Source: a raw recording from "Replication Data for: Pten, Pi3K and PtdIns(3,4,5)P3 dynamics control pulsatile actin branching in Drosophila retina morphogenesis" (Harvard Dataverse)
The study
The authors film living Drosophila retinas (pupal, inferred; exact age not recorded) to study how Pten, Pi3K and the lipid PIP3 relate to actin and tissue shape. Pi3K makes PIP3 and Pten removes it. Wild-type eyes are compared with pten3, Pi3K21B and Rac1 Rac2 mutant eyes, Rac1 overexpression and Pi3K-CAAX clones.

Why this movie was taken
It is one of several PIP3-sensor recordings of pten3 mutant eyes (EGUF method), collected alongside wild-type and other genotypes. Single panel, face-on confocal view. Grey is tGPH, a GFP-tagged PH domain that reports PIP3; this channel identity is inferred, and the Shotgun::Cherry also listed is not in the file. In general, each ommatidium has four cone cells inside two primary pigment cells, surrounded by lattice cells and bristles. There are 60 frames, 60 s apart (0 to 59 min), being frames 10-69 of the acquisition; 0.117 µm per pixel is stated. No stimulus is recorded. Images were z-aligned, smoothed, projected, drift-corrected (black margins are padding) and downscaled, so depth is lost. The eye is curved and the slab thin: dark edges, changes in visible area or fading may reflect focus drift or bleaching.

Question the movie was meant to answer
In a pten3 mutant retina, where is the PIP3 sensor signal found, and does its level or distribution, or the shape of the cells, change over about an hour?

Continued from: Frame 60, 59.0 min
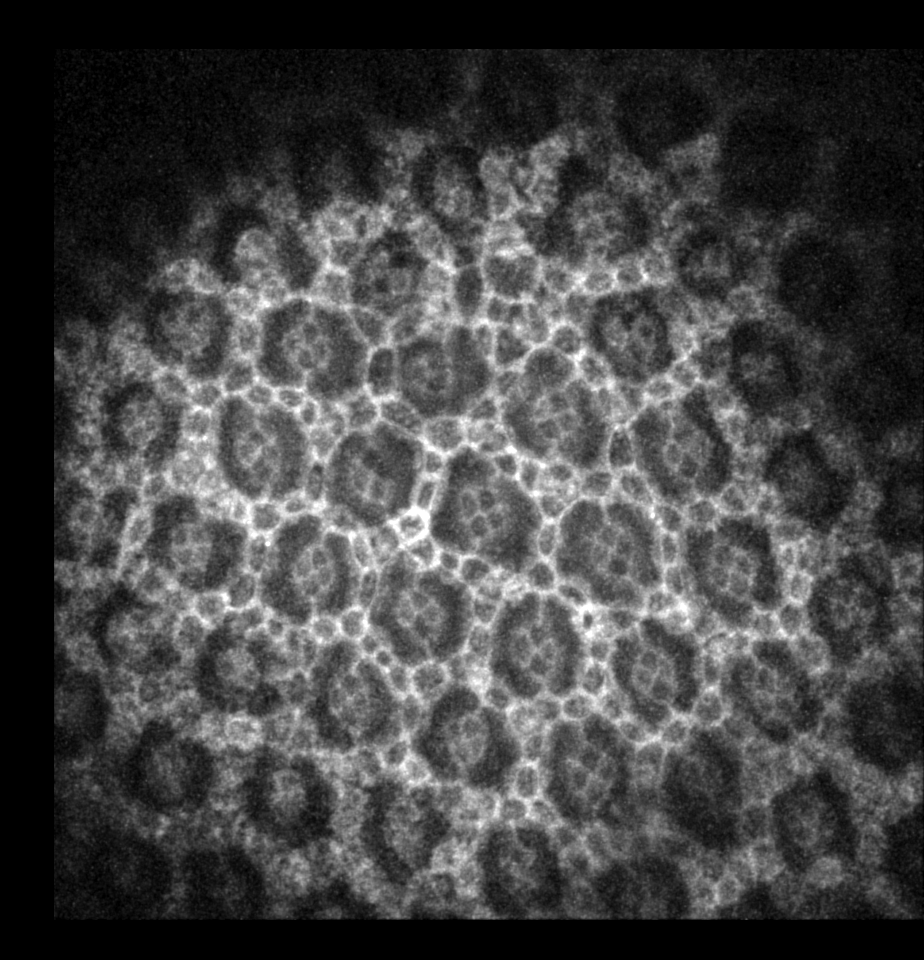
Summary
In the pupal retina, lattice cells hold a mesh around ommatidia, each with cone cells inside primary pigment cells, and junctions must survive while actomyosin pulls on them. Pi3K makes PIP3 and Pten removes it, so pten3 cells should clear it less effectively. From 0 to 59 min, tGPH stayed strongest at lattice-cell contacts, weaker on cone cells and low inside primary pigment cells.

Within this stable framework, individual lattice cells changed area out of step: across about 130 small cells the typical variation was 12 percent, with almost no correlation between cells. One just left of centre widened from about 9.4 to 12.5 µm² by 12 min, stayed wide to 24, contracted to 9.3 by 28, changed little to 46, shrank to 7 at 49 to 50 and reopened to about 8.8 by 59. Its tGPH filled in during narrowing, yet its rim stayed bright after reopening. Another bright cluster, below centre at 16 to 24 min, resolved into separate outlines by 32. I saw no clear neighbour exchange. Actomyosin pulsing probably drives these changes; PIP3 turnover, membrane crowding and focus could all alter the signal.

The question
The movie answers the question partly. It shows clearly where tGPH sits: lattice contacts dominate throughout. Distribution changes locally and reversibly, and lattice cells change shape, best seen just left of centre at 0, 12, 28, 50 and 59 min. There is no sustained tissue-wide rise; mean signal in the centre drifts down by about 3 percent, and focus drift or bleaching could hide a modest change. Brightness cannot be compared between recordings, but distribution can. In two wild-type recordings the cone-cell core is dimmer than the surrounding primary pigment cells, whereas here the core is brighter than primary pigment cells by roughly a third, and a second pten3 eye differs from wild type in the same direction more weakly. That fits more sensor on membranes and less in the cytoplasm without Pten, but stage and section depth may differ. A membrane marker unrelated to PIP3 is needed to separate recruitment from crowding.

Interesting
First, the cell left of centre contracts twice, roughly 20 min apart, and ends with a rim about 15 percent brighter relative to nearby tissue than at the start. It might be a site of persistent PIP3 or folded membrane. I am fairly confident of the area changes, but not their cause. Imaging tGPH with a myosin reporter and a neutral membrane marker would test which changes first.

Second, in the upper-centre lattice a large cell keeps a dim interior from 0 to 59 min, and the cell beside it widens from about 20 to 35 µm², the largest lasting shape change I measured. Spreading, pulling by neighbours or a drifting section level could explain it. Confidence is moderate for the growth, low for the cause; fate markers and z-stacks would help.

Third, some ommatidia look irregular: one above centre shows a rounded core rather than four clear cone profiles, and many are separated by clustered lattice cells. Immaturity, altered patterning or section level could explain this. Confidence is low; z-stacks with junction labelling in staged pten3 and wild-type eyes would allow cell counts.

